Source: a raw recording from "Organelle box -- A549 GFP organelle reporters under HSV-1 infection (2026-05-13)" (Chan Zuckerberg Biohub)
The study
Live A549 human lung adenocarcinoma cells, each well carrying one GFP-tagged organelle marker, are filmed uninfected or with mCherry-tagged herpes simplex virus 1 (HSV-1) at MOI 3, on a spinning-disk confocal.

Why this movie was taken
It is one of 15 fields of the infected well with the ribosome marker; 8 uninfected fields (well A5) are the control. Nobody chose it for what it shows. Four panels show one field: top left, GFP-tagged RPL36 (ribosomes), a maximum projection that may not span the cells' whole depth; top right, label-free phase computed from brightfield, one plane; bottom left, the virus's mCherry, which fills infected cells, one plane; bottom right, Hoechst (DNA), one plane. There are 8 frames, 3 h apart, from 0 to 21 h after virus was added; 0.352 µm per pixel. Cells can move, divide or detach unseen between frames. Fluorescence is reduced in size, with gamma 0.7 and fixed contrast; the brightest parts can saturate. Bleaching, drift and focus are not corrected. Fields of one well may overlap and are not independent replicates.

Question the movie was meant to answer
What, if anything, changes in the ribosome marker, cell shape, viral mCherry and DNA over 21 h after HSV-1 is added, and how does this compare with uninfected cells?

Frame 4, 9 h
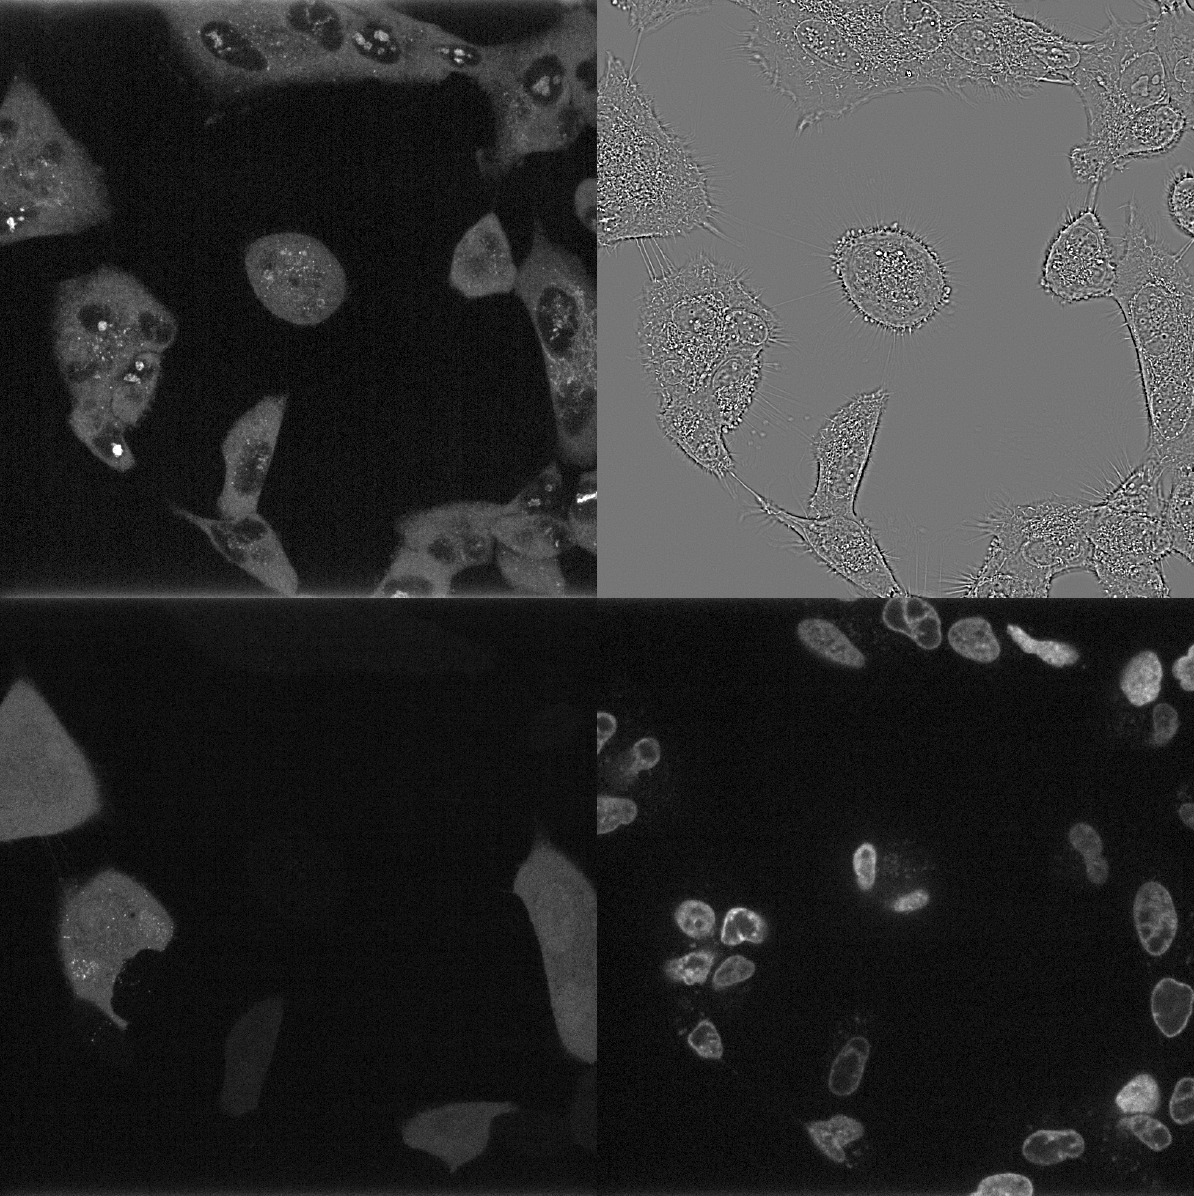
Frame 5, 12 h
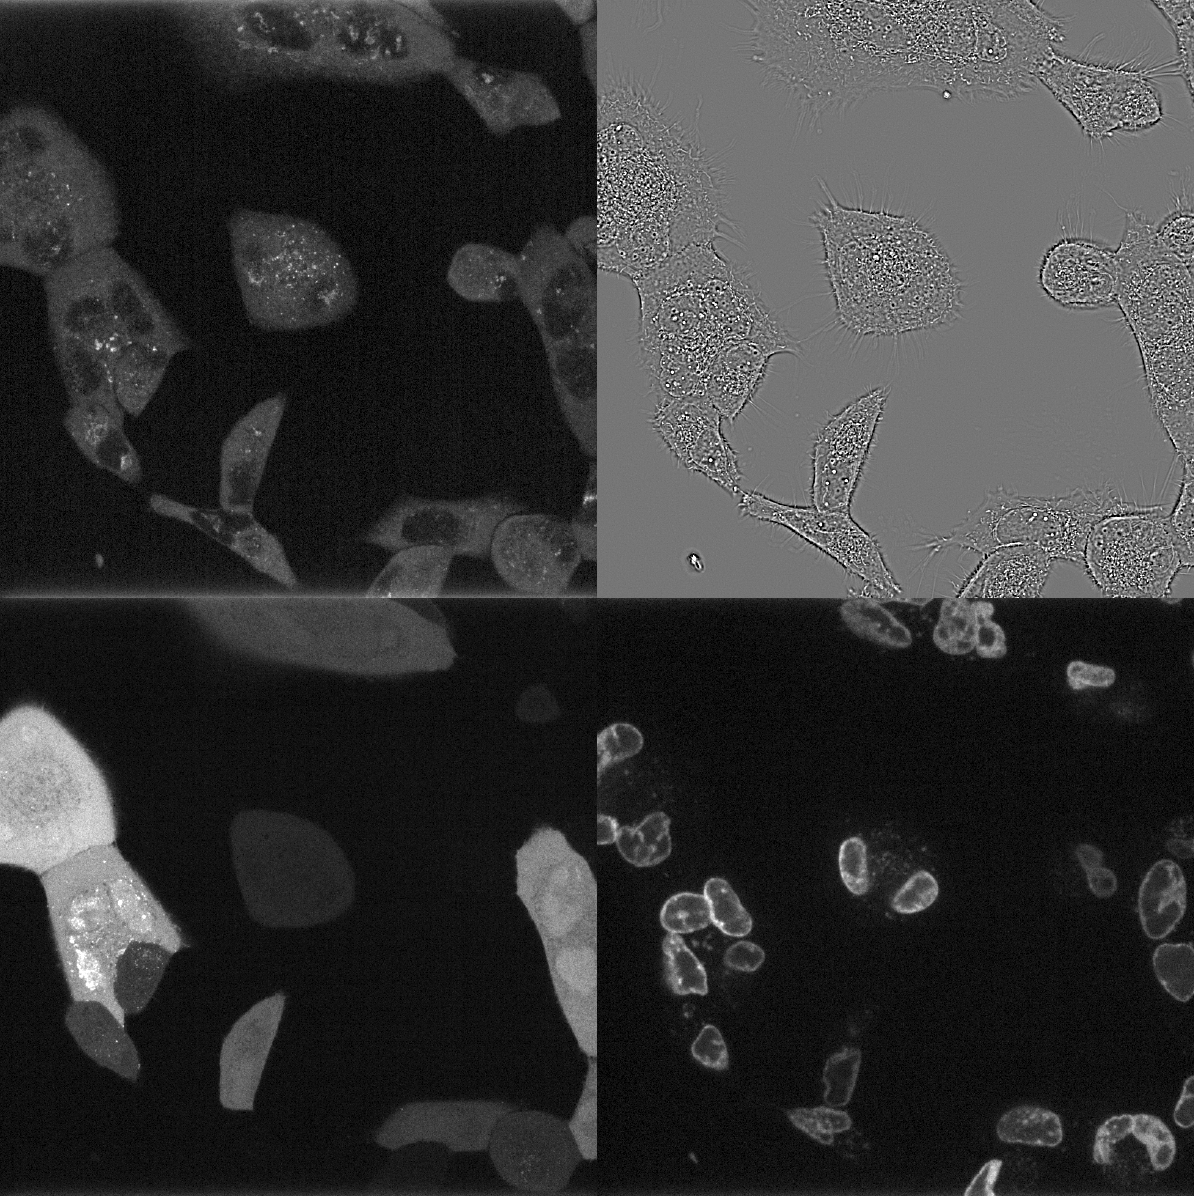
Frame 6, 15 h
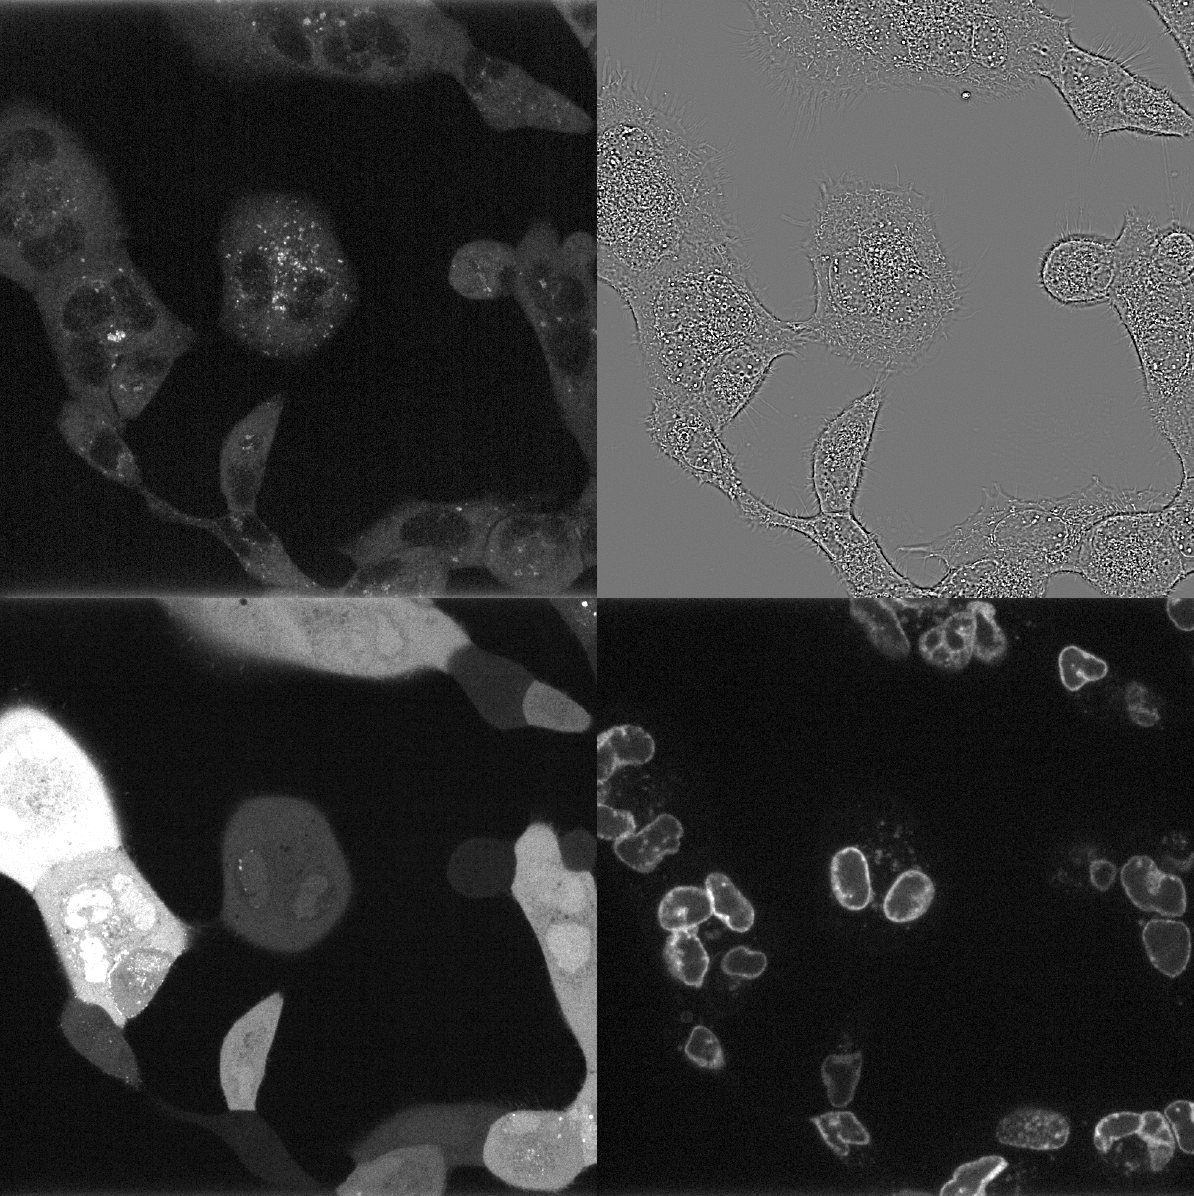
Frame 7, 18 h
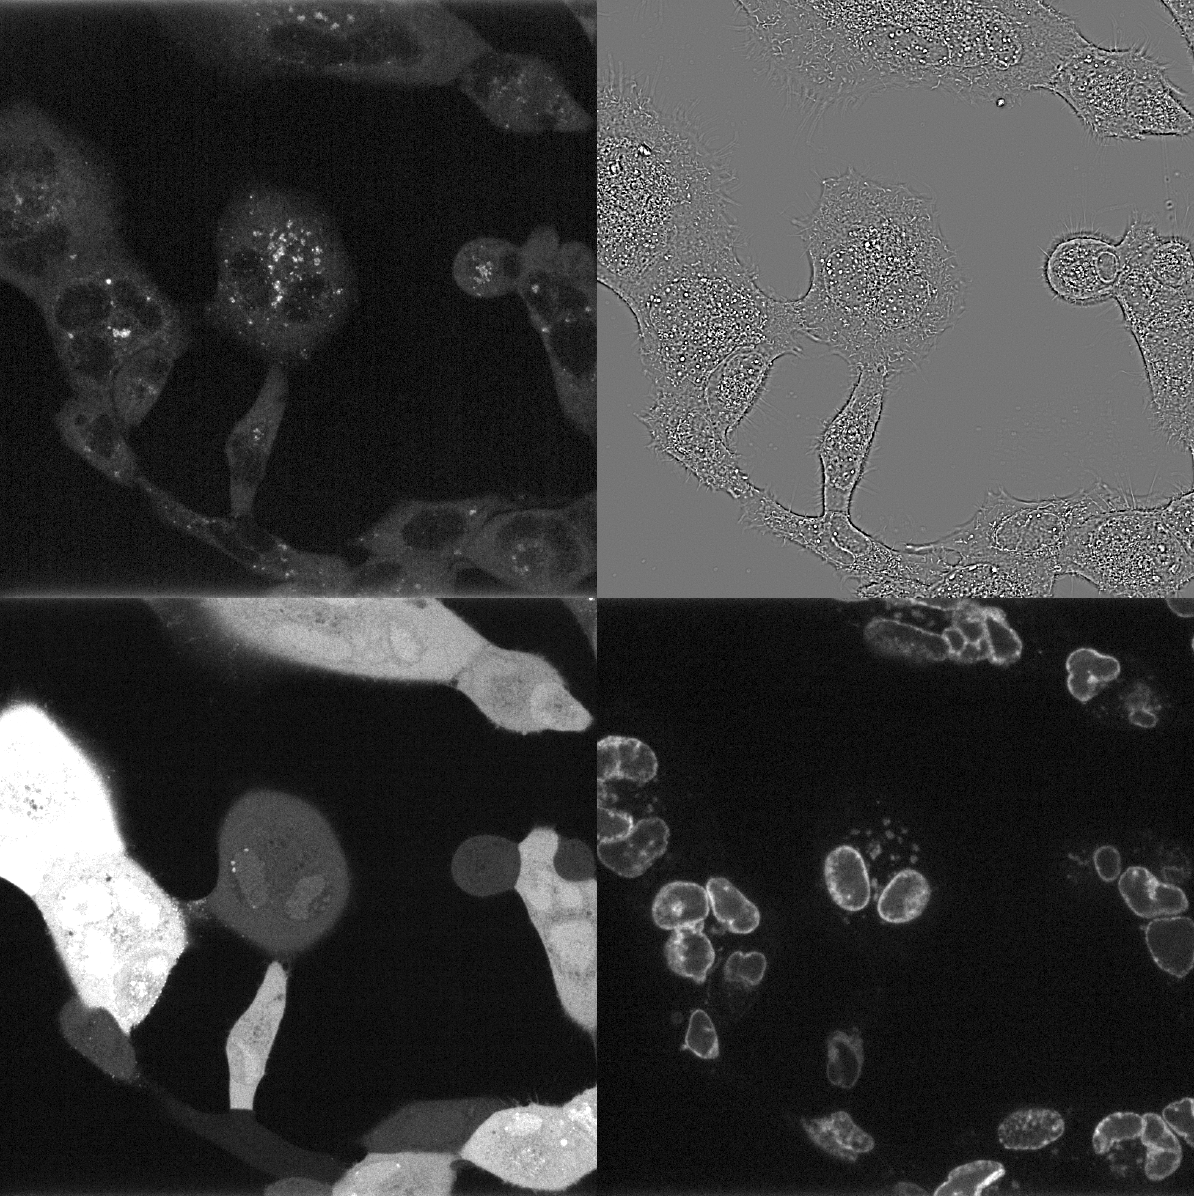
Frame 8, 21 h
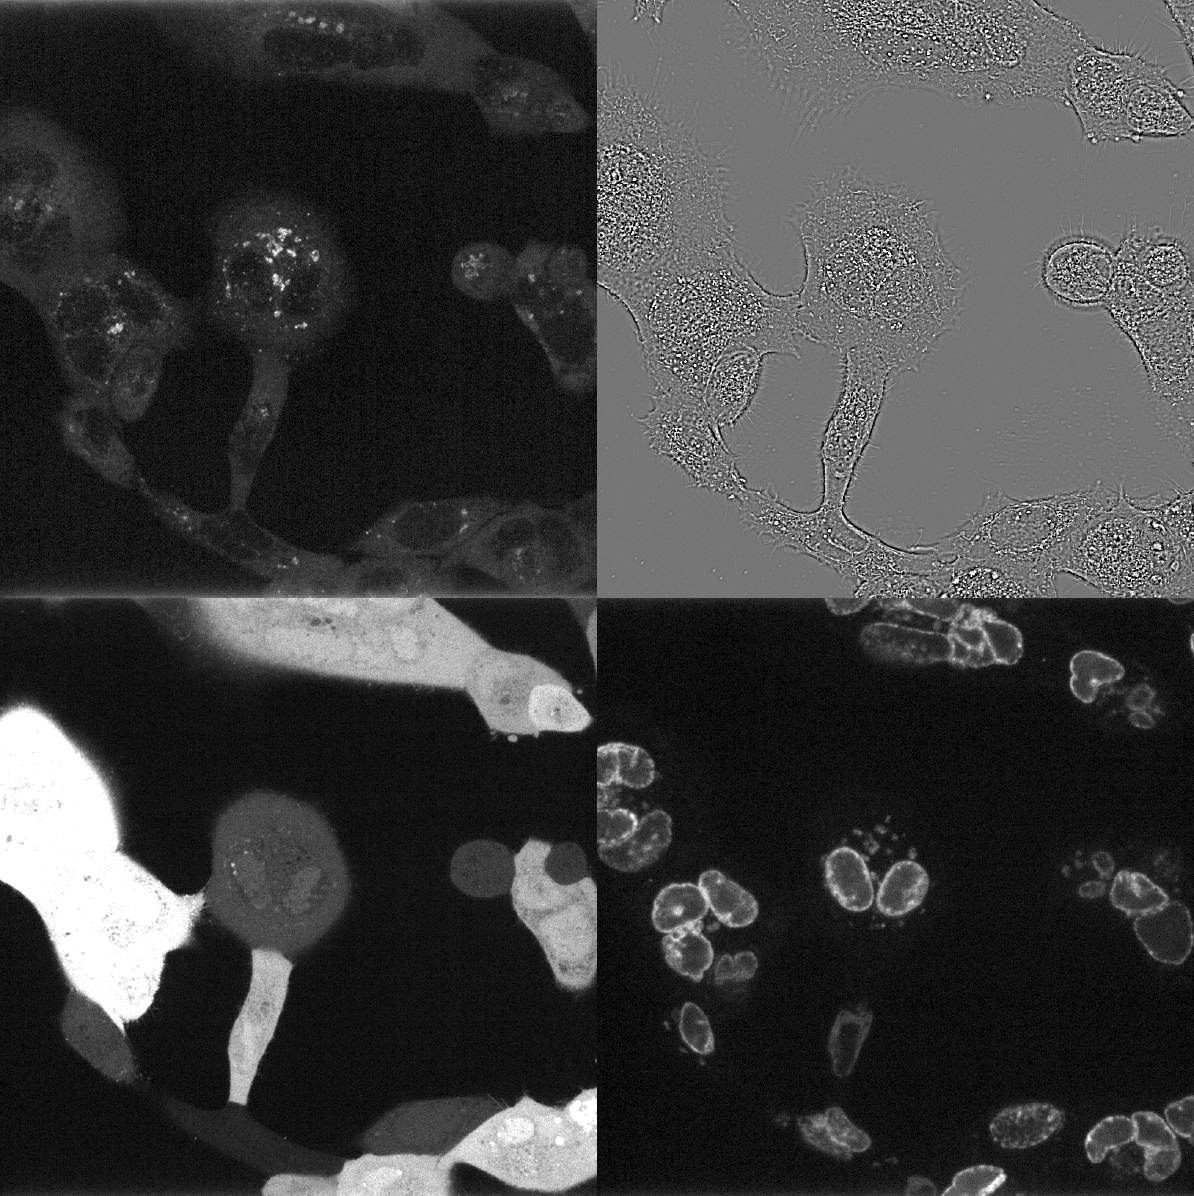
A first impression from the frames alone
Coarse RPL36 bodies coincide with extranuclear Hoechst spots in a late infected cell. Seen: RPL36 puncta in this cell become conspicuous by 15 h, coarsen by 18 h and stay clustered between the nuclei to 21 h, and extranuclear Hoechst spots come to coincide with them. Bleed-through is unlikely, because bright nucleoli earlier gave no matching Hoechst spots and Hoechst-bright nuclei are dark for RPL36. Inference: degradative bodies may be collecting ribosomes together with nucleic acid (cellular, mitochondrial or viral), or acidic bodies may be trapping dye beside ribosomal aggregates. Overall RPL36 falls as they grow, so selective ribosome removal is possible. Two other infected fields show no general Hoechst signal at puncta, so this may be specific to one cell state.

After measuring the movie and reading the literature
Ribosome-marker and DNA-dye spots coincide, also without virus
Late in herpes infection, bright ribosome-marker bodies beside the nuclei also glow in the DNA-dye channel; weaker spots of this kind occur in uninfected cells and glow faintly in a third, empty channel, so ordinary lysosome-like granules are the likeliest answer, although this could not be tested on the late infected bodies themselves.

No test available here identifies these bodies or shows why they form. There is no lysosome marker, dye-free or GFP-free control, or z-stack, and mCherry blocks the red-channel test in late infected cells.

What is seen is solid for the central binucleate cell. By 18-21 h Hoechst spots outside its nuclei sit on coarse RPL36-GFP bodies, with correlations of 0.69 and 0.63 against shifted maxima of 0.22 and 0.43 (images). The bodies become fewer and brighter between 15 and 18 h, although puncta were already present at 0-3 h.

The cell is not special and the virus is not required. Perinuclear overlap exceeded 97.5% of shifts in 20 of 35 infected nuclear clusters at 15 h and 16 of 35 at 21 h, and in 3 of 30 and 17 of 47 uninfected clusters. It is thus earlier and stronger in the infected well, and spreads in the control well too. One infected field, B5_9, is not significant at 18-21 h, and one control, A5_2, is not at 15 h. Hoechst nuclear edges sharpen more in infected fields, through focus, cell shape or viral chromatin changes, so part of the timing and of the infected-control difference may be optical. Only one well of each was filmed with this marker.

The fall in RPL36 does not accompany body growth: most GFP is lost by 9 h, and later totals are roughly level, with 5-8% in bodies. Projection depth makes these totals approximate.

Uninfected cells offer a red channel without mCherry. There, 95 spots positive for GFP and Hoechst carry a red excess of 2.85 against a null near zero; GFP-only and Hoechst-only spots carry 0.18 and 0.45. Both fields agree, as do 11 of 11 testable frames; nuclei show no red excess over their surroundings. Granules may recur between frames. This suggests broad emission, as from lipofuscin-bearing lysosomes, in these spots; extending it to the late infected bodies is inference. Acid-shifted Hoechst is possible, since the first reader's bleed-through argument covered only neutral nuclear dye, but the published shift needed pH 3 or below and Hoechst-only spots are hardly red.

My reading, about 70%, is perinuclear lysosomes or residual bodies holding trapped dye and/or autofluorescent material and perhaps some RPL36. That matches the first reader's second alternative. Selective ribophagy is not shown.

The record has no paper. The nearest paper opened describes Hoechst turning green at low pH; the nearest HSV-1 result puts ribosomal proteins into nuclear domains. What is left as new is a description. The archive's LAMP1 wells and single-label controls would decide it.

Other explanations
A. Ribosome delivery to lysosomes by bulk autophagy or ribophagy, dye trapped in the same bodies. For: excess per body rises about fourfold from 9 to 18 h; overlap is stronger in infection (20 of 35 against 3 of 30 clusters at 15 h). Against: bodies hold about 5-8% of cell GFP at 15-21 h and GFP loss precedes growth; lysosomes usually degrade GFP (abstract of PMC9385206, not opened). RPL36 contributes materially: about 0.35, compatible with the best explanation. Infection-induced selective ribophagy: about 0.07. Needed and not runnable: LAMP1/LC3, rRNA, inhibitor.
B. Green signal from Hoechst itself. For: acid or UV shifts Hoechst to green with redder tails; green-blue scaling tightens late (rho 0.27, 0.49, 0.57). Against: in fixed cells green appeared only at pH 3.0 or below; Hoechst-only spots carry little red (0.45; -0.03 in A5_2); many green bodies lack Hoechst. About 0.15. Needed: GFP-free stained cells.
C. Lipofuscin-type autofluorescence in all channels. For: red test. Against: bodies brighten within hours; red test covers uninfected and 0-3 h spots only. About 0.35 as a major contributor (overlaps the best explanation).
D. Real cytoplasmic or viral DNA in ribosome bodies. Viral DNA cannot explain uninfected spots; cellular or mitochondrial DNA does not explain red. About 0.07.
E. Better focus or thicker cells make the overlap visible. For: Hoechst edge sharpness rises in infected fields (about 0.06 at 0 h to 0.18-0.19 at 21 h) more than uninfected (0.07 to 0.09-0.13). HSV chromatin margination also sharpens edges, so this is undecided. It may explain timing and the infected-control difference, not the coincidence itself. About 0.4 as a material contributor to timing.
F. Chance overlap, misregistration: excluded for the central cell by shifts and best offset 0-1 pixel.
G. A one-cell oddity: excluded.

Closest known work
Nearest: PMC6392149 (opened): Hoechst shifts from blue to green at low pH or under UV and can mimic GFP. Same: a false-positive route for blue-green coincidence. Differs: nuclear laser damage, no infection.
PMC4246133 (opened): acid-generated green Hoechst 33258, seen at pH 3.0 and below in fixed cells, none at pH 6.0. Differs: fixed cells, related dye.
PMC11623935 (opened): lysosomes trap fluorescent weak-base molecules. Passages read did not concern Hoechst.
PMC12204162 (passages opened): in HSV-1 infected fibroblasts RPL3, RPS6 and 5.8S rRNA were followed to nuclear VICE domains while cytoplasmic signal falls. Differs: nuclear, no cytoplasmic Hoechst-positive bodies.
PMC4403807 (opened): autophagy modestly reduced early or unchanged in HSV-1 infection, with gradual recovery at 12-30 h.
PMC6952998 (passages opened): review of autophagic ribosome turnover.
Abstract only: PMC12439944, RNA reaches lysosomes by autophagy; PMC9809949, lysosome-derived autofluorescent material.
Left as new: only the descriptive case of RPL36-GFP/Hoechst-positive perinuclear bodies, stronger in one HSV-1 infected A549 well than in one control well. No paper found reports it.

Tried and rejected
Faulty masks: a zero-iteration dilation filled the whole frame, voiding the nuclear averages in a check's bleed test, parts 1 and 3 of a check and the focus proxy; all redone in a check. Central-cell totals in a check used the correct mask. Border glow inflated early Hoechst counts and the red null; borders were excluded in checks. The first overlap test used a low GFP threshold and was swamped by cytoplasmic texture. The first central-cell mask merged bodies with nuclei. Unfavourable or uninformative: B5_9 not significant at 18-21 h and A5_2 not at 15 h; weak per-cell correlations in two uninfected cells (0.04-0.19); mCherry at late bodies median ratio 1.03-1.18, yet one B5_3 cell has dark mCherry holes near them. Searches on HSV-1 ribophagy and lysosome enlargement found no direct match.

Could processing make it? GFP is a maximum projection and Hoechst one plane, so vertical stacking can add chance overlap (shifts control for this locally) and focus can hide or reveal Hoechst. Shrinking and video compression could alter sizes but not place matching spots in separate panels. Fixed contrast and gamma do not create it; the central cell's bodies are not set by saturation in a check's check.

